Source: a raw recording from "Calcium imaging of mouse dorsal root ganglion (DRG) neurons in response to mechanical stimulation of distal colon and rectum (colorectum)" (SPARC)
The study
The authors keep mouse colorectum, spinal nerves and DRGs (T12 to S1) connected ex vivo in warm Krebs solution, stimulate the colorectum mechanically and then chemically, and record which sensory neurons respond and where they lie.

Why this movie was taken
It is one of many recordings made to survey colorectal afferents across ganglia, and was not chosen for what it shows. It films a live S1 ganglion (female, 29.9 weeks, saline group) in widefield. VGLUT2 sensory neurons express GCaMP6f, brighter when calcium rises. The stimulus, read from the file name, is probably graded colorectal distension (15 to 60 mmHg); onset times are not recorded. Only a small share of a ganglion's neurons serve the colon. Top: fluorescence as deposited, reduced in size. Bottom: same field, aligned, showing each spot's rise over baseline relative to its surroundings (black none, white 4%), lightly smoothed; it hides field-wide changes, and focus shifts, movement or debris can light it up. Rings or crescents there during shifts are probably dust. One frame in 12 of 2100 was kept (175), so brief events can be missed. No time stamps; complete recordings last about 30 to 35 s. Scale unknown.

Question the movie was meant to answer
Do any neurons in this ganglion change calcium during colorectal stimulation, and if so which, where and when?

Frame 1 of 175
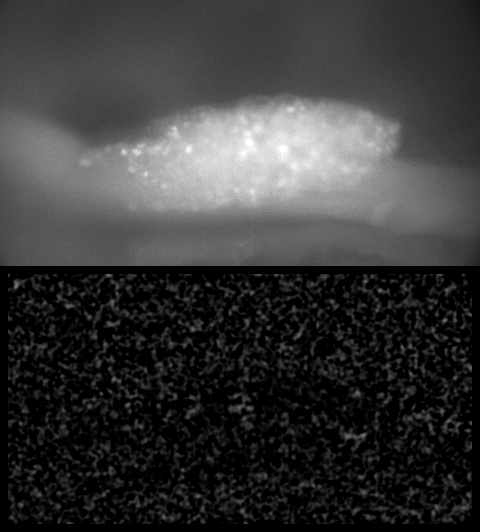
The ganglion is at or near rest, with no neuron clearly above its calcium baseline. It is a swelling packed with sensory cell bodies, and the paler bands continuing from its ends are probably the dorsal root and spinal nerve. Each neuron sends one axon that splits, one branch to the periphery and one to the spinal cord. From other work, S1 afferents reach the mouse colorectum through the pelvic nerve, but S1 held only 8.3% of the colorectal afferents in a survey of L5 to S1 [PMC6513768]. Stretching the gut wall opens mechanosensitive channels in their endings, and spikes that invade the soma open voltage-gated calcium channels, so GCaMP6f brightens. Distension, if that is the stimulus here, should therefore light up only the few somata wired to the colon, and graded pressure could separate low- from high-threshold afferents.

Individual VGLUT2 somata stand out as round spots, sharpest at the tapered end, while those in the thick middle blur into glow from cells above and below. Their unequal resting brightness probably reflects indicator level, depth and resting calcium, so a bright cell is not necessarily a firing one. In the relative-change map most faint patches mid-ganglion and toward the blunt end are arcs rather than soma-shaped, probably the edges of dust shadows. One small compact spot near the blunt end could be a soma slightly above baseline, but it is too weak in this noisy first frame to call firing.

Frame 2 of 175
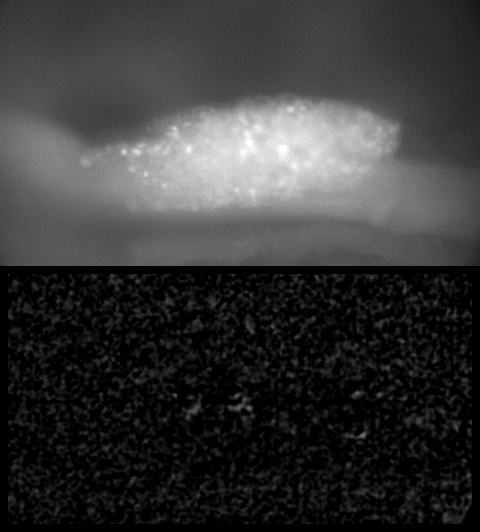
The ganglion stays close to rest: no soma gains calcium over this interval, roughly 0.2 s if the recording is complete. GCaMP6f in a soma invaded by a burst of spikes would usually start to brighten on about this timescale, so no strong new volley appears to have reached these cell bodies. That could mean the stimulus has not begun, or that it is below the threshold of the afferents in view.

The faint patches mid-ganglion and toward the blunt end keep their places and stand out a little more, partly because the surrounding noise is weaker. Most are streaks and crescents that outline rather than fill a cell body, which dust shadows on the optics or a slight position difference from baseline would explain better than firing. One patch near the blunt end is different: it is compact and lies on a single soma, so that cell may already hold slightly more calcium than at its baseline, from sparse spikes or slow change. It does not rise between these two frames, so it cannot yet be called a response.

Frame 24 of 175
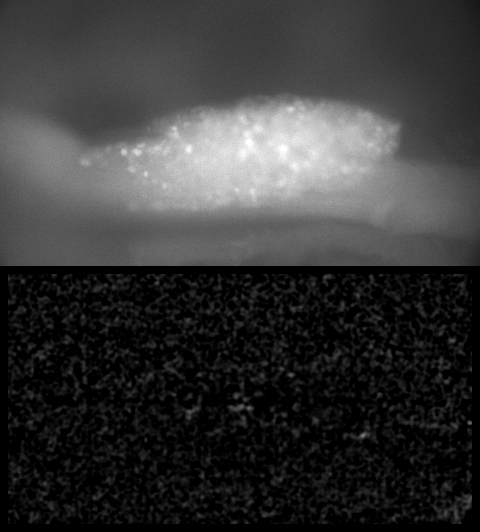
One neuron near the blunt end probably fired briefly, and the rest of the ganglion stayed at rest. Over roughly 4 s (if the recording is complete), the compact spot on its soma, faint at the start, strengthened to a peak at frame 8 and sank into the noise by about frame 17, a swing of about 3%. A short burst of spikes could do this: calcium enters through voltage-gated channels, then pumps and buffers clear it and GCaMP6f dims. The ganglion did not shift during this interval, and the crescent just below the spot, probably the edge of a dust shadow, barely changed, so movement explains the spot poorly. Drifting debris is not excluded, although the spot stays on one soma.

The stillness of the tissue also gives no sign that the gut was being filled or pulled. In another ganglion of this series, many afferents brighten when the ganglion is displaced in steps, probably by distension. This transient came without any displacement, so it is more likely spontaneous firing than a response to a pressure step, though a stimulus that moves nothing cannot be ruled out. No group of afferents has been recruited.

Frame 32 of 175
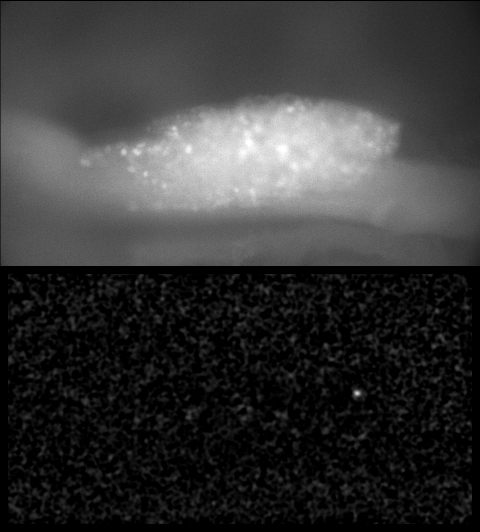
The neuron near the blunt end is now probably firing again: its soma gains calcium while its neighbours stay at rest. Its spot is only faint at frames 26 to 28, then strengthens steadily to the current frame, in under a second if the recording is complete, and has not yet begun to fall. This fits spikes arriving faster than pumps and buffers can clear calcium, so GCaMP6f signal accumulates. The rise is only a few percent and hard to see in the raw fluorescence, probably because glow from cells above and below dilutes it. It lies on the same soma as the earlier transient, so repeated firing of one cell is likelier than drifting debris.

The whole ganglion moves by about a tenth of a soma's width between frames 26 and 28 and then holds its new position. The crescent and mid-ganglion patches fade as it moves, as dust shadows would, but the spot keeps climbing after the tissue has stopped, so displacement alone does not explain it. If the shift marks the gut being filled, this would be a distension response beginning almost at once. The same cell fired earlier without any shift, however, so coincidence with spontaneous firing remains possible.

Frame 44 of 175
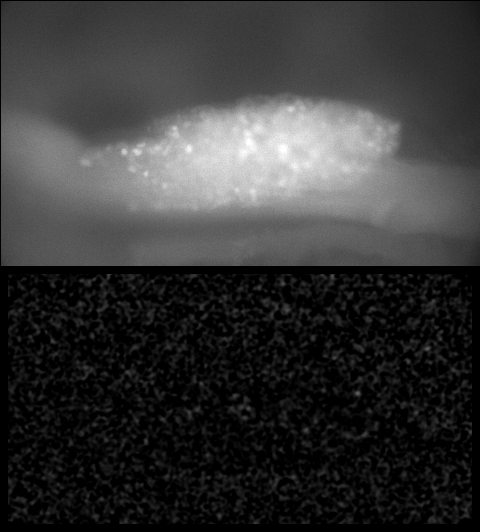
The neuron near the blunt end has probably slowed sharply, and its soma is clearing the calcium it gained. Its signal stays high through frame 37, drops at frame 38 and is almost in the noise by frame 40: a plateau of about a second, then a decline of roughly half a second, if the recording is complete. Spikes arriving in a short burst would hold calcium up while entry matched removal; once they stop, pumps and buffers take over and GCaMP6f dims. A small rebound on the same soma at frames 42 and 43, fading by frame 44, could be a few further spikes, though it is weak.

The spot faded in place without drifting, which weakens the floating-debris explanation. No neighbour joined it, and the weak crescent and mid-ganglion patches only flicker. The ganglion meanwhile stays close to the position it moved to just before the burst. If that displacement reflects a held distension, the cell stopped firing steadily while the stretch went on. Mouse rectal afferents can discharge throughout a held stretch [PMC3791392], so this brief burst fits rapid adaptation or spontaneous firing better than a slowly adapting afferent.

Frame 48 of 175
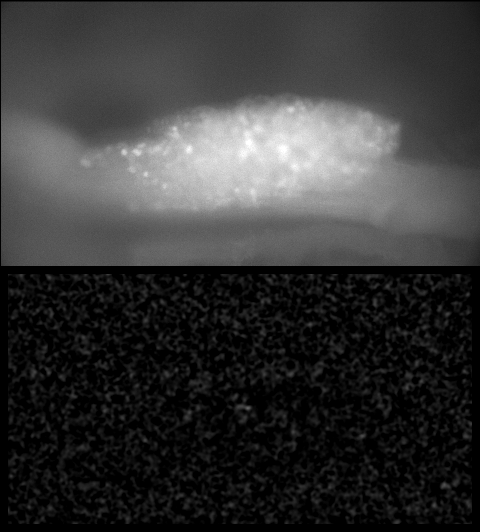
The ganglion has returned to rest: the neuron near the blunt end finishes losing its calcium signal, and no other soma takes over. Its last faint trace is weaker at frame 45 and indistinguishable from noise from frame 46 on, so over this interval, roughly 0.7 s if the recording is complete, too few spikes reach the soma to outpace calcium removal. This supports a brief burst rather than sustained firing, although sparse single spikes could go undetected beneath the glow of overlying cells.

The mid-ganglion patch stands out slightly more at frames 47 and 48, but as a short streak beside already bright somata, and the crescent near the blunt end only flickers. Both still fit a small position or focus offset better than calcium entry. A faint patch also appears beyond the ganglion, where no neuronal somata are visible, a reminder that weak spots here need not be neurons. There is still no sign of a group of distension-sensitive afferents being recruited.

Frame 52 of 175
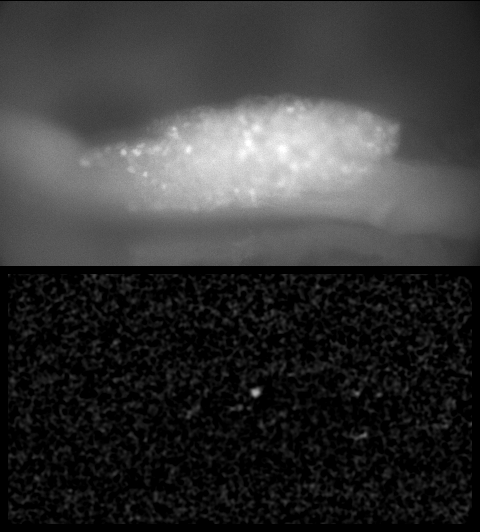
A second neuron, this one in the middle of the ganglion, has probably begun to fire. Its soma gains about 4% between frames 51 and 52, within about 0.2 s if the recording is complete; the hint at frame 51 is probably temporal smoothing. So abrupt a rise fits a volley of spikes reaching the soma and opening voltage-gated calcium channels together, whereas the blunt-end neuron climbed over several frames. The signal fills a round area on an already visible soma, unlike the arcs beside it.

The ganglion steps partway back toward its starting position at the same moment, about 24 frames (4 to 5 s) after its first shift. Distension steps in an earlier study with this preparation lasted 5 s [PMC6513768], so the gut may just have been emptied, and this could be a response to release. The returning crescent near the blunt end fits dust and tissue realigning, but no such round spot was seen when the tissue lay in much the same place at frames 28 to 40, so movement explains the new spot poorly. The blunt-end neuron's own spot has also risen weakly since frame 50, before the shift, so it may be firing again. One fresh event cannot separate evoked from spontaneous firing.

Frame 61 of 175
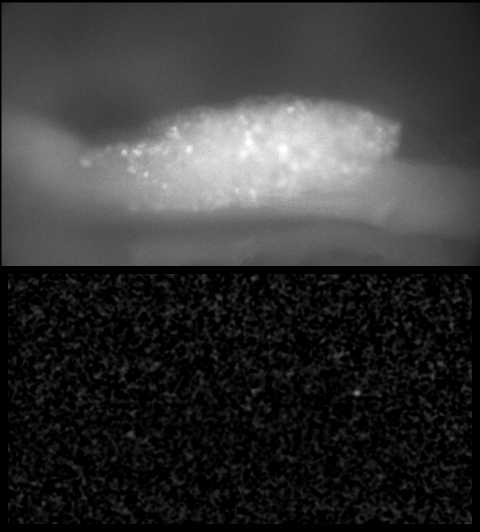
The mid-ganglion neuron has fired one brief burst and is now clearing its calcium, and the blunt-end neuron has fired alongside it. The mid-ganglion signal peaks at frame 53, is clearly lower by frame 55, faint by frames 57 to 59 and almost in the noise at frame 61: a rise of a few tenths of a second, then a decline of over a second, if the recording is complete. Fast entry through voltage-gated channels followed by slower removal by pumps and buffers gives this asymmetry. The lack of a plateau suggests a short volley rather than sustained discharge.

The blunt-end soma peaks at frame 54 and falls by frame 58, so the two cells were active together for about a second. The crescent below it rises and fades over the same frames, but that is probably dust; the spot lies on the soma active before and need not share its cause. From frame 59 the ganglion shifts again, further than the first time, and the blunt-end soma brightens to frame 61 while the crescent fades. That could be the start of a response to a second, larger distension. Neither cell has yet shown sustained firing, and no group of afferents joins them.

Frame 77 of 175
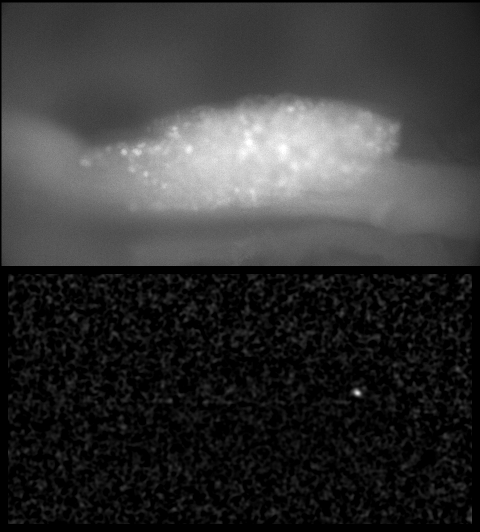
The neuron near the blunt end is now probably firing continuously, its soma calcium held well above baseline while the other cells stay at rest. Its signal is moderate from frame 62 to 64, jumps by frame 66 and then stays high, with only small fluctuations, to frame 77: about 2 s so far, if the recording is complete. GCaMP6f would have dimmed noticeably after a single burst, as it did in the mid-ganglion neuron, now lost in the noise. A plateau therefore implies that repeated spikes keep calcium entry roughly balanced against pumps and buffers.

The spot stays compact and fixed on the same soma, without the crescent below, so neither movement nor drifting debris explains it well. The ganglion meanwhile holds the displaced position it reached at about frame 61, so the discharge coincides with what is probably a second held distension, and it outlasts the burst during the first. A slowly adapting colonic afferent excited more strongly by a higher pressure would fit. So would a cell that fires on its own, since this one was also active before any displacement.

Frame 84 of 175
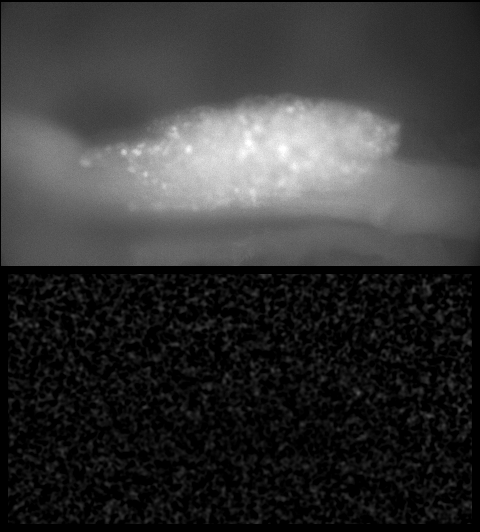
The neuron near the blunt end has probably stopped firing, or nearly so, and its soma is clearing the calcium held through the plateau. Its signal weakens from frame 78 to 80, recovers a little at frames 81 and 82, then falls at frame 83 and is close to the noise at frame 84, a decline of just over a second if the recording is complete. A single silencing would usually give a smooth decay, so the partial recovery suggests that spiking slowed before it ceased, with pumps and buffers then outrunning entry, though noise could produce the same step.

The final fall comes as the ganglion steps back toward its earlier position between frames 83 and 84, about 24 frames (4 to 5 s) after it shifted. A held distension ending there would fit a discharge that lasts while the gut is stretched and stops near release, though the slowing began several frames before. The spot fades in place and no neighbour changes with it. The cell's other bursts did not all match displacements in this way, so one good match cannot establish that pressure drove it. No other afferent has joined it.

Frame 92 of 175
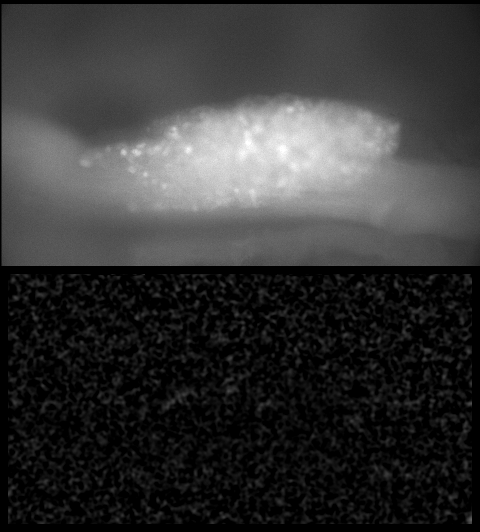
The ganglion is back near rest and then, at the end of the interval, is displaced again. The blunt-end neuron loses the last of its calcium signal: its spot is weaker at frame 85 and lost in the noise from frame 87, so pumps and buffers have cleared what the discharge left behind. For the remaining second or so, if the recording is complete, any spikes are too sparse to lift GCaMP6f visibly, which confirms a bounded episode of firing. No other soma convincingly gains calcium.

Between frames 91 and 92 the whole ganglion jumps by about a quarter of a soma's width, its largest single move so far. This comes about 32 frames after the second displacement began, the same spacing as between the first and second. Such regularity fits a programmed pressure stimulus better than spontaneous gut contractions, so a third distension has probably just started. The faint oblique patch that appears along the upper margin toward the tapered end at frame 92 spans more than one cell and arrives with the jump, so movement and dust shadows explain it better than calcium entry. No afferent has yet answered this step.

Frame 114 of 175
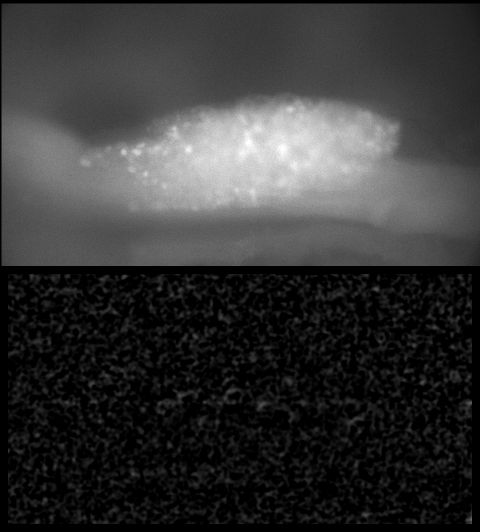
The blunt-end neuron probably fires one brief burst while the rest of the ganglion stays near rest. Its soma brightens from frame 100, peaks at frames 101 and 102 and is back in the noise by frame 105, about a second in all if the recording is complete. The rise, two to three percent above its quiet level, lies on the soma active before while the tissue is still, so a short volley of spikes that pumps and buffers soon clear fits better than movement. A weaker rise at frame 95 is too slight to call. The mid-ganglion neuron does not resume.

The ganglion stays in the displaced position it reached at frame 92 throughout, so the gut is probably still distended. If so, the cell answered this held stretch with one burst rather than the plateau it gave during the previous one, which is not what a faithful slowly adapting pressure sensor should do. Adaptation, or firing unrelated to pressure, would fit.

The oblique patch breaks into thin arcs, joined by others mid-ganglion and toward the blunt end. They outline rather than fill somata and appear with a straight camera seam crossing tissue and background alike, as dust shadows would.

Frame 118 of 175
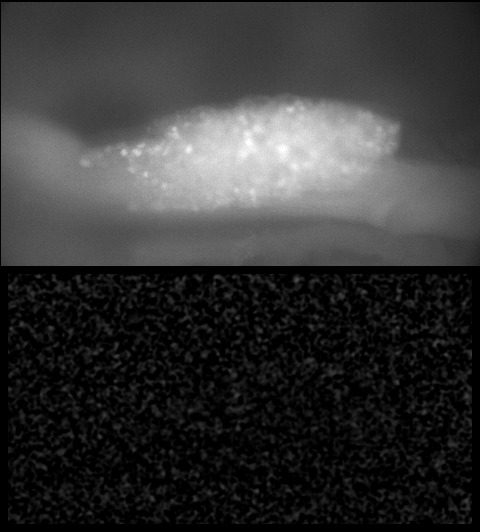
The ganglion is at rest and steps back toward its earlier position, and no soma gains calcium over this interval of roughly 0.7 s (if the recording is complete). The two neurons active earlier remain indistinguishable from noise, so any spikes reaching them are too few to outpace calcium removal.

The step back comes between frames 116 and 117, about 25 frames after the ganglion was displaced, close to the duration of the two earlier displacements. That repeat fits a third timed distension now being released. The mid-ganglion neuron, which fired at the end of the first displacement, does not do so here, so a response to release is not a consistent property of that cell.

The thin arcs mid-ganglion and toward both ends go with the step, together with the straight line crossing tissue and background and a patch at the edge of the field, well away from the somata. Separate neurons clearing calcium would be expected to fade at their own rates, so the joint loss strengthens the dust explanation for the arcs. With those gone, the absence of firing is more convincing, though weak activity in deep or blurred cells could still be missed.

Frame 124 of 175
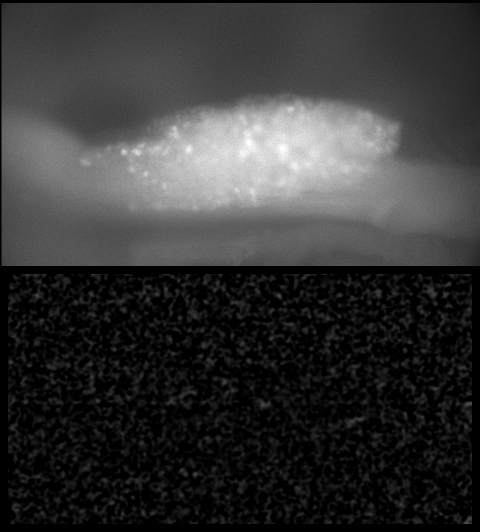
The ganglion remains at rest: no neuron shows a clear calcium rise over about 1 s, if the recording is complete, so any spikes reaching these somata are too few to outpace calcium removal. The tissue lies near its earlier position until frame 123, which fits a pause between distensions, and begins to shift again at frame 124, about 32 frames after the last displacement began. A fourth distension has probably just started.

A small spot at the lower margin near the blunt end is faintly visible at frames 119 and 120, then flattens into a weak streak that by frames 123 and 124 lies a little further into the tissue. A soma filling with calcium should brighten in place as a disc, so this changing shape and position fits a dust shadow that the tissue slides past. A faint compact spot also appears mid-ganglion at frame 124, as the tissue moves. It does not lie on the neuron that fired there earlier and is more likely another such shadow than the start of a transient.

If distension is the stimulus, its beginning has so far recruited no afferent in view.

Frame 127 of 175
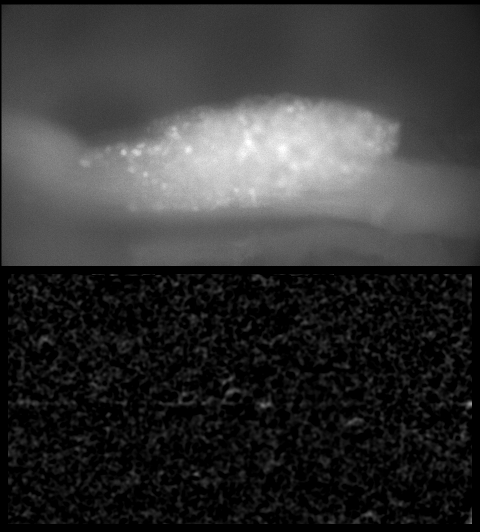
The ganglion remains at rest but has shifted to its furthest position yet, about half a soma's width from where it began, and no soma shows convincing calcium entry over roughly 0.5 s, if the recording is complete. The move completes at frame 125 and then holds. It is the fourth at about the same interval, and each has been larger than the last, which is what a staircase of rising gut pressure pulling on the nerve would produce. No pressure record accompanies the movie, so this remains an inference.

The thin arcs mid-ganglion and toward the blunt end return together, along with the straight seam crossing tissue and background and a patch at the field's edge, away from any soma. Independent neurons would not be expected to switch on in step with non-neuronal spots, so these are dust shadows and camera pattern showing through as the tissue moves past them. The mid-ganglion spot seen at frame 124 brightens with this set and lies on the seam, so it belongs with them. Neither neuron that fired earlier visibly resumes at what is probably the strongest stretch so far, though weak firing could be hidden.

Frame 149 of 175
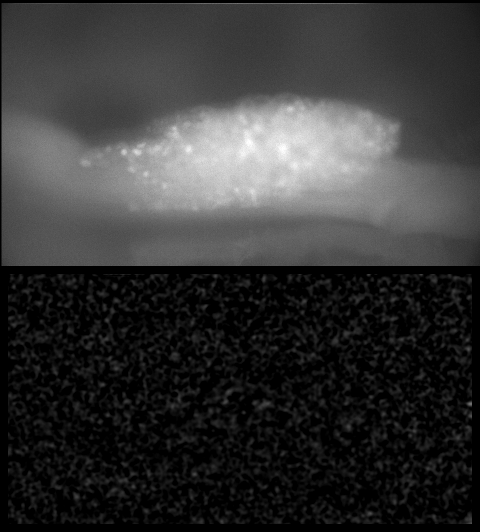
The ganglion stays close to rest for about 4 s more, if the recording is complete, with at most one weak transient. The blunt-end soma brightens slightly over frames 138 to 141 and is back near noise by frame 144, a rise of about one to two percent that a few spikes could cause, but close to the limit of detection and partly amid nearby arcs. The mid-ganglion neuron stays silent.

The arcs mid-ganglion and toward the blunt end keep nearly the same shape through frame 145, then are almost gone by frame 149, together with the seam and most of the patch at the field's edge. Sharing their timing with non-neuronal spots marks them as dust and camera pattern. The displacement that exposed them is held from about frame 125 and begins to reverse at frame 149, again about 24 frames.

If this was the highest pressure step, it recruited no group of afferents here, and the blunt-end cell answered far less than during the second displacement. A pressure-coding afferent should do the opposite, unless it adapts or fatigues. Pinpoint spots along the lower margin flicker at frames 138 and 145 without building into a transient, and deep or weakly responding cells could be missed.

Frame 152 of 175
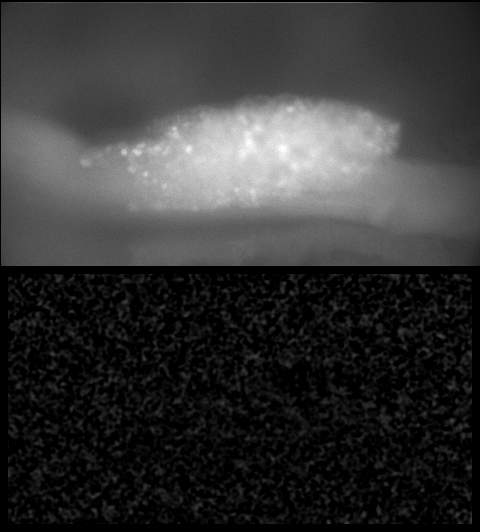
The ganglion is at rest: no soma gains calcium over this interval of roughly 0.5 s, if the recording is complete. The tissue finishes stepping back by frame 150 and then holds still. The last weak traces mid-ganglion and near the blunt end, still just visible at frame 149, sink into the noise by about frame 151, leaving the somata indistinguishable from the tissue around them. This completes the joint fading described before.

With those dust offsets gone, a rise as strong as the earlier ones in the blunt-end or mid-ganglion neuron should be easy to see, so both are probably silent or firing only sparse spikes that calcium removal can keep up with. The simplest reading is that the fourth distension has just been released, with no response to release in either cell, but without a pressure record this cannot be confirmed.

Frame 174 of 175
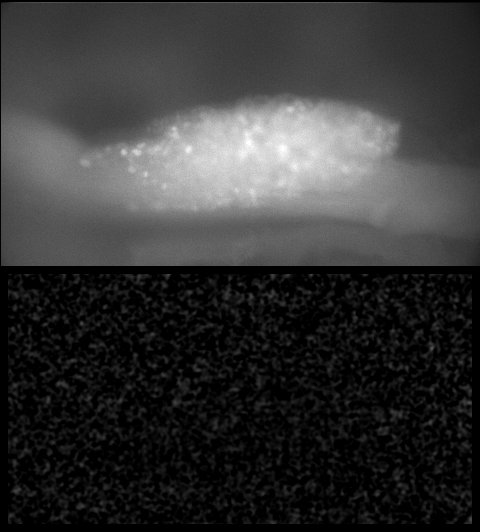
The neuron near the blunt end probably fires two brief, weak bursts, while the rest of the ganglion stays at rest. Its spot, absent at frame 152, rises abruptly to frame 155, dips at frames 157 and 158, returns at frames 159 and 160 and is lost in the noise by frame 163, under 2 s in all if the recording is complete. A few spikes in each burst would admit only a little calcium, which pumps and buffers could clear this fast. A still weaker flicker around frame 170 is too slight to call.

The ganglion holds its position throughout, without crescent, arcs or seam, so displacement explains the spot poorly. The stillness also suggests that no distension is in progress, so this activity is more likely spontaneous, or a late after-effect of the last stretch, than a direct response. It lies on the soma active earlier, which fits intermittent firing in one cell. Across the movie only this neuron and the mid-ganglion one are credible responders. Either could serve the colon, but neither fired in step with every displacement, and no group of afferents was visibly recruited.

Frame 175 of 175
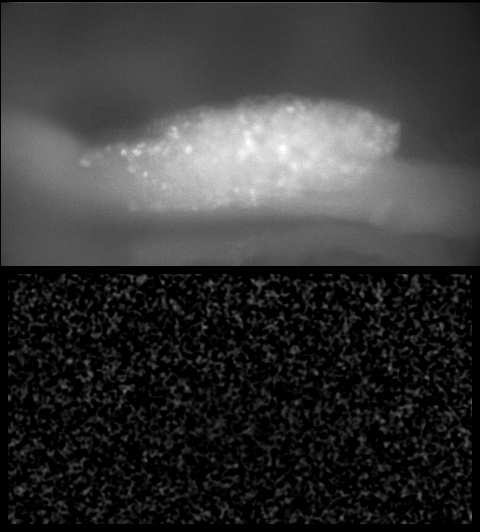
The ganglion ends the movie at rest: no soma gains calcium in this last step of roughly 0.2 s, if the recording is complete. The relative-change map grows grainier, but over neurons, nerve and empty background alike, so this is noise, probably because the smoothing has fewer frames to draw on at the end, and not a ganglion-wide calcium rise. That noise could hide a weak transient, but not one as strong as the earlier ones.

Neither the blunt-end neuron nor the mid-ganglion one is visibly firing, so calcium removal has kept both near baseline. Their earlier episodes remain the only credible responses, mostly brief and overlapping only once, when the ganglion stepped back from its first displacement. That would fit a ganglion in which few neurons serve the colon. The blunt-end cell also fired while the tissue was still, however, so spontaneous firing fits at least part of its activity, and without a pressure record the movie cannot show that distension drove either cell.

